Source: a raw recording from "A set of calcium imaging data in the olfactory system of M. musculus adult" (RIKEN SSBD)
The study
Two-photon calcium imaging in living adult mice of olfactory sensory neurons and of mitral/tufted cell dendrites in olfactory bulb glomeruli, under controlled nasal airflow and odor. Series vary airflow rate, odor, dilution, and periodic versus continuous airflow.

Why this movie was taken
It is one trial of a concentration series; sister trials use other dilutions or acetophenone. The mouse is tracheotomized, with artificial sniffing, one cycle per 0.6 s (inferred). The odor is guaiacol 1:300 (from the file label). GCaMP3 brightens when calcium rises; the cell type, mitral/tufted, is inferred. Both panels show the same 505 x 24 µm strip, 0.66 µm per displayed pixel. Top: fluorescence, gamma 0.8, lightly smoothed. Bottom: dF/F against the mean of 48-53 s, blurred by 4 µm; black no change, red +30%, yellow +80%, white +150% or more, blue -25%, cyan -50%. There are 198 frames, 0.111 s apart, each the mean of 3 scans, covering 48.0-69.8 s of a 73 s recording. Odor onset was not recorded; about 55 s is inferred from other trials' signals. Motion and bleaching are uncorrected, detector offset is not subtracted, and strong signals may clip. No structures are labelled.

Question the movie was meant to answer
Does the calcium signal change along the strip during the trial, and if so where, when, in which direction, and with what relation to the sniff cycle?

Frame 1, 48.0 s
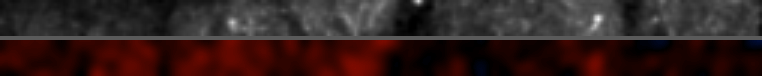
The strip crosses the glomerular layer of a living mouse's olfactory bulb. In each glomerulus, the axons of sensory neurons sharing one odorant receptor release glutamate onto the apical dendritic tufts of mitral and tufted cells, while local interneurons shape the exchange. Depolarization and spikes in these dendrites let calcium in, and GCaMP3 reports it with a lag of some hundreds of milliseconds, so 0.6 s sniffs should appear as smoothed ripples. The textured patches, one with fine fibre-like processes, are probably dendritic neuropil of several glomeruli. The dark gaps between them may be blood vessels or unlabelled tissue, and the few bright spots could be cell bodies or thick dendrites.

Because the mouse breathes through its trachea, the experimenter sets nasal airflow, and the trial asks which glomeruli guaiacol at 1:300 recruits and whether they follow the sniffs.

The system is now in its resting, presumably pre-odor state, but not uniformly quiet. Dendrites on the fibrous patch's side of the main dark gap sit modestly above their baseline mean, while most tissue beyond it lies near zero. This could be one phase of an airflow-driven sniff response, as sensory neurons can be mechanosensitive, or spontaneous activity or slow drift; one frame cannot separate them.

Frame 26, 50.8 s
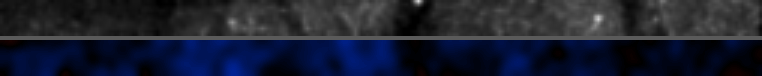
The dendrites ripple with every artificial sniff around a stable resting calcium level. In the fibrous patch and its neighbour, GCaMP3 peaks near 48.0, 48.6, 49.3, 49.8 and 50.4 s and falls below its mean between each pair, swinging about 15% from trough to peak. The low at 50.8 s is the next trough. This regular 0.60 s period makes the early elevation one phase of a cycle rather than slow drift.

Each sniff probably drives these glomeruli through mechanosensitive sensory neurons that excite the tufts. In other work, airflow alone activates about half of rodent glomeruli, to receptor-dependent degrees (PMC13116878). Coupling looks glomerulus-specific here too: the dim far end and the tissue just beyond the main gap swing only about 6%, and the tufts past a second, narrower gap about 3%. Lateral sniff-linked movement is far too small to make these ripples, although small axial focus shifts could contribute. No lasting recruitment is seen before the inferred odor time.

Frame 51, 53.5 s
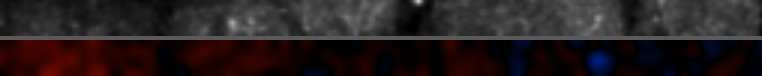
The dendritic tufts keep following every sniff, with no lasting recruitment. In the fibrous patch and its neighbour, GCaMP3 peaks near 51.0, 51.7, 52.2, 52.9 and 53.4 s and dips below its mean between them, with the same 0.60 s period and little change in size. There is no slower wave in these two glomeruli. Tissue beyond the main gap joins with smaller swings.

The glomeruli do not peak together: the neighbour lags the fibrous patch by roughly 0.04 s and the dim far end by roughly 0.08 s. At 53.5 s the fibrous patch is therefore already back near its mean while the neighbour and far end are still raised. Such offsets probably reflect receptor-specific input timing, and they argue against one uniform focus shift, though not against local motion.

One compact bright structure beyond the main gap, possibly a small soma or thick dendrite, behaves differently. It fades steadily through this interval, continuing a decline already under way at the start, while surrounding neuropil only ripples. Its calcium may be falling after spontaneous activity, or it may be slipping out of focus.

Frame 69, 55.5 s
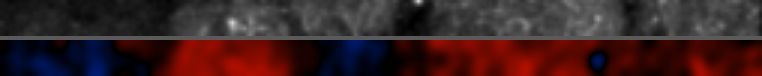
Odor-driven recruitment has probably begun. Through 54.6 s the tufts ripple with each sniff, and at 55.0 s most of them pass through an ordinary sniff trough. By 55.2 s GCaMP3 in the fibrous patch's neighbour has climbed to about 20% above baseline, more than twice its usual sniff peak, while the fibrous patch reaches about 11%, barely above its own. The neighbour slips to about 10% and is back near 20% at 55.5 s, close to where its pre-odor rhythm would give a trough, while the fibrous patch has returned to about baseline. The neighbour's dendrites thus hold extra calcium, as expected if guaiacol adds receptor-driven glutamate release to the airflow rhythm.

Beyond the main gap, the tissue between the two gaps rises from 55.3 s to about 15%, and the tufts past the narrower gap to about 10%, one sample after the neighbour. Glomeruli differing in receptor sensitivity or input strength could produce that stagger. The dim far end slips a few percent below baseline and misses its next sniff peak, perhaps through interneuron inhibition or loss of its airflow drive. Opposite changes in structures that hold position argue against a uniform focus shift. Later sniffs must show whether recruitment lasts.

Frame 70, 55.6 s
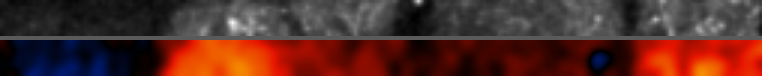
Guaiacol recruitment is now strong and glomerulus-specific. Within one 0.11 s sample, GCaMP3 in the fibrous patch's neighbour climbs from about 20% to roughly 45% above baseline. The tufts beyond the narrower gap jump from about 10% to roughly 33%, well outside the earlier sniff ripple. A steep synchronous rise across a whole patch fits a volley of receptor-neuron glutamate depolarizing many tufts together, with dendritic spikes and calcium entry.

The tissue between the two gaps instead slips from about 14% to 8%, so it follows its own timing rather than that of the tufts on the far side of the narrower gap. Its brief rise may have been a weak first response, now in its sniff trough or perhaps curbed by inhibition. The fibrous patch recovers to about 16%, a larger step than its ordinary ripple would give at this phase, so it too is probably being recruited. The dim far end stays a few percent below baseline. Sharp response borders at anatomical gaps, with structures holding position, favour separate receptor inputs over a focus shift. Whether the response lasts remains open.

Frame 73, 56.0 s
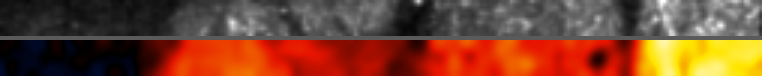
Guaiacol now drives glomeruli in a staggered sequence within a single sniff. The fibrous patch's neighbour peaks near 57% at 55.75 s and eases to about 40% by 56.0 s, while the fibrous patch rises to about 33% and falls to 23%. Beyond the narrower gap, the tufts more than double to 77% by 55.75 s, reach about 98% at 55.9 s and dip to about 90%, so their first large sniff response crests slightly later than the neighbour's.

The tissue between the gaps climbs from about 8% to 36% as the neighbour and fibrous patch decline. After its weak first rise, its stronger response thus crests about 0.2-0.3 s after the neighbour's, a third to half of a sniff. Different receptor sensitivities, or delayed release from inhibition, could set that lag; in other work, excitatory input to glomeruli begins at variable latencies within an inhalation (PMC8059884). The compact structure there rises with its surroundings, from about 7% below baseline to 8% above, so its cell may share some of this drive, although signal from surrounding neuropil could contribute.

The dim far end's dip fades without any excitation, leaving inhibition or lost airflow drive possible.

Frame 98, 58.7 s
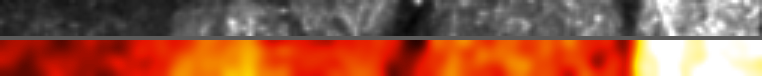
Guaiacol recruitment has lasted several sniffs, and every responding glomerulus carries the rhythm at its own phase. Tufts beyond the narrower gap build from about 90% to sniff peaks near or above 150%, the top of the measurable scale, yet still swing by roughly 30 points each sniff, because strong input reloads calcium before GCaMP3 can fall far.

The fibrous patch and its neighbour swing by about 25 points every 0.6 s. The fibrous patch runs between about 12% and 40%, suggesting phasic input on a modest sustained response. The neighbour reaches 68% at 56.3 and 57.0 s, then its peaks ease to about 56% by 58.7 s, perhaps early adaptation. It now peaks about 0.06 s ahead of the fibrous patch, although before odor it trailed by about 0.04 s. The tufts beyond the narrower gap trail the fibrous patch by about 0.08 s and the tissue between the gaps, peaking at about 54%, by about 0.16 s. Guaiacol therefore probably shifts when in the sniff each glomerulus fires, not only how strongly.

The dim far end starts climbing near 56.5 s and gains about 20%, with its own late ripple, perhaps from weak, slowly building input. The compact structure rises to about 20-25% with a ripple matching its surroundings, which suggests shared drive or neuropil contamination.

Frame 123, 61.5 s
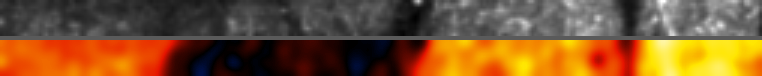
Guaiacol recruitment is becoming uneven, and at the end of this interval the odor has probably stopped. The neighbour adapts sniff by sniff: its peaks fall from about 56% at 58.7 s to 50, 43, 37 and 30% by 61.1 s. The fibrous patch holds its peaks near 33% until 60.6 s, and the tufts beyond the narrower gap hold theirs near 145% until 60.7 s, so weakening is not shared by all early responders. The dim far end gains instead, its sniff peaks climbing from about 34% to 49%. These opposed trends argue against uniform bleaching or focus loss and fit receptor-specific adaptation or slowly facilitating input. The far end's sharp border against its falling neighbour makes scattered light a poor explanation.

From 61.2 s the pattern breaks. The tufts beyond the narrower gap drop from about 120% to 83% within 0.25 s, and the fibrous patch and its neighbour fall to about baseline. The tissue between the gaps, whose peaks had eased from 64% to 50%, does the reverse and jumps to about 70% at 61.3 s. A smaller jump appears there at the same time in a sister acetophenone trial, so it is probably an off-response, from released inhibition or from an airflow change as the odor is switched.

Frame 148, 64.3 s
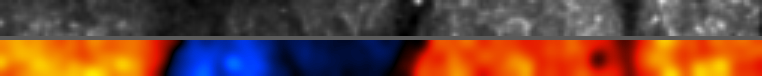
Guaiacol's excitation now collapses in some glomeruli, probably because the odor has ended; responses in a sister acetophenone trial end at the same time. The fibrous patch and its neighbour fall straight through the next sniff peak, from near baseline to about 15% and 20% below it by 62.1 s. The fibrous patch then ripples again between about -5 and -15%. The neighbour sinks to about -23%, and its ripple is only about 4 points, a quarter of its size before odor. That near-loss of rhythm suggests its tufts have lost the airflow drive that supported their resting calcium. In other work, suppressed mitral/tufted calcium was nearly always accompanied by reduced glutamate input (PMC8059884), although interneurons holding these tufts down remain possible.

Beyond the narrower gap, GCaMP3 falls to about 30% by 62.3 s, then slowly rebounds to sniff peaks of 50-60%. Tissue between the gaps stays near 60% until 62.0 s, then steps down to ripple around 40-50%; its compact structure falls to about 10-20%. The dim far end keeps climbing, to about 55%. Lingering odor or persistent network activity could sustain these. Opposite changes in stationary structures argue against uniform bleaching or focus loss.

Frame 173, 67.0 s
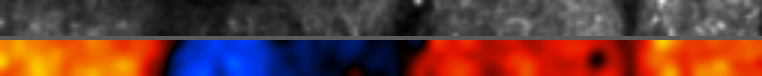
Most of guaiacol's after-effects now persist, while sniff-locked ripples continue on top. The fibrous patch's neighbour stays about 20-25% below baseline with only a faint ripple, so its tufts are probably held down by lost excitatory drive or sustained inhibition. The fibrous patch still swings by about 10 points and is partly recovering: its sniff peaks rise from about -6% at 64.8 s to baseline at 66.6 s, and its troughs from about -15% to -11%.

Beyond the narrower gap, the tufts wander slowly between about 40% and 68%, highest at 65.8 s, so the slow rebound has not continued. On top of this they peak about 0.3 s after the fibrous patch, half a sniff, although during guaiacol they trailed it by only about 0.08 s. Changed input latency or lateral inhibition could cause such a shift.

Tissue between the gaps eases from about 40% to 33%, peaking about 0.17 s after the fibrous patch, and its compact structure ends near 5%. The far end holds around 55-60%, with clear sniff ripples. In the neighbour, GCaMP3 fell from peak to below baseline within a second at the end of excitation, so calcium in the far end is probably still being resupplied by lingering odor or network activity.

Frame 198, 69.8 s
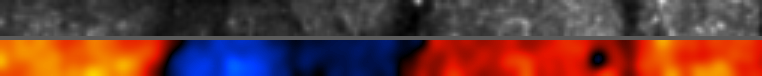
Guaiacol's after-effects have settled into a glomerulus-specific pattern that fades only slowly, with sniff-locked ripples on top. The fibrous patch returns to about baseline at every sniff peak and dips about 10-12% below it in every trough, so its recovery has stalled rather than reversed. Its neighbour stays about 20-25% below baseline, still with a ripple of only about 5 points, fitting lost drive or sustained inhibition.

Tissue between the gaps weakens to about 20% near 68 s, rebounds to 38% at 68.6 s and eases to 25-30%. Its peaks keep trailing the fibrous patch by roughly 0.16 s, about a quarter of a sniff, so the two are offset rather than opposite. The tufts beyond the narrower gap reach about 65% at 68.0 s, then decline to about 35-40%. Their peaks still come close to half a sniff after the fibrous patch, so these two are nearly in antiphase. The far end eases from about 57% to 50%, probably as continuing input weakens, though slow drift remains possible. The compact structure hovers around baseline, with its own brightness fading further against the surrounding neuropil.

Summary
In olfactory bulb glomeruli, sensory axons sharing one receptor release glutamate onto mitral/tufted dendrites (cell type inferred). Calcium then enters, and GCaMP3 reports it with a lag. From 48 to about 55 s, the tufts rippled around baseline every 0.60 s, by about 15% in the fibrous patch and its neighbour and 3-6% elsewhere, probably through airflow-sensitive input.

Guaiacol probably recruited the fibrous patch's neighbour first, at 55.2 s. Tissue between the gaps and tufts beyond the narrower gap followed weakly at 55.3 s, and the fibrous patch clearly at 55.6 s. The tufts beyond the narrower gap reached about 150% and held until 60.7 s. The neighbour peaked near 68% and then weakened with each sniff, while the dim far end climbed slowly from about 56.5 s.

Near 61.2 s the strong response collapsed, while tissue between the gaps briefly jumped to about 70%. The neighbour then sat about 20-25% below baseline to the end, and the fibrous patch partly recovered. The far end held near 50-60%, tissue between the gaps eased from 45% to about 28%, and tufts beyond the narrower gap varied from 30% to 68%. Adaptation, odor offset and interneuron inhibition are possible causes.

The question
Yes, calcium changes along the strip, and the movie answers where, when and in which direction clearly. Staggered recruitment at 55.2-56.0 s has borders at anatomical gaps. By 64.3 s excitation and suppression coexist in neighbouring glomeruli, and this persists at 69.8 s.

The relation to the sniff cycle is clear in relative terms. All five glomerular regions lock to the same 0.60 s rhythm, weakest beyond the narrower gap before odor. During guaiacol, relative to the fibrous patch, the neighbour leads by about 0.06 s, tufts beyond the narrower gap trail by 0.08 s, and the far end and tissue between the gaps trail by about 0.15-0.16 s. Before odor the neighbour trailed by 0.04 s, so guaiacol shifts timing as well as amplitude. Afterwards the tufts beyond the narrower gap trail by about 0.3 s, half a cycle. Airflow was not recorded, so phase relative to inhalation and absolute odor latency remain unknown. Lateral motion is too small to explain the ripples; axial motion is uncorrected, and the scale tops out at 150%.

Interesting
1. The fibrous patch's neighbour responds first, adapts, then stays suppressed for about 8 s with its sniff ripple cut from about 17 to 4-5 points. In the sister acetophenone trial it falls to a similar level during odor and loses its ripple, then recovers within about a second. This probably marks the floor left when airflow-driven excitation is lost; suppressed mitral/tufted calcium usually accompanies reduced glutamate (PMC8059884). Receptor adaptation or presynaptic inhibition could remove the drive. Imaging sensory axon terminals, or blocking GABA receptors locally, would separate these.

2. The far end dips as others rise, then gains calcium and keeps it near 50% after the odor. It barely changes in the acetophenone trial, so generic drift is unlikely. Slowly facilitating input, slow odor clearance, network activity or released inhibition could sustain it. I am confident of the late rise and less sure of the early inhibition. Recording odor concentration and varying pulse length would test this.

3. Tissue between the gaps jumps just as the strong glomerulus collapses, and does so more weakly at the same time in the acetophenone trial. This may be an off-response or an effect of switching airflow. Blank-air switching trials would decide. The compact structure there fades before odor, rises by about 40 points during it and fades again; neuropil contamination and focus leave its identity open.

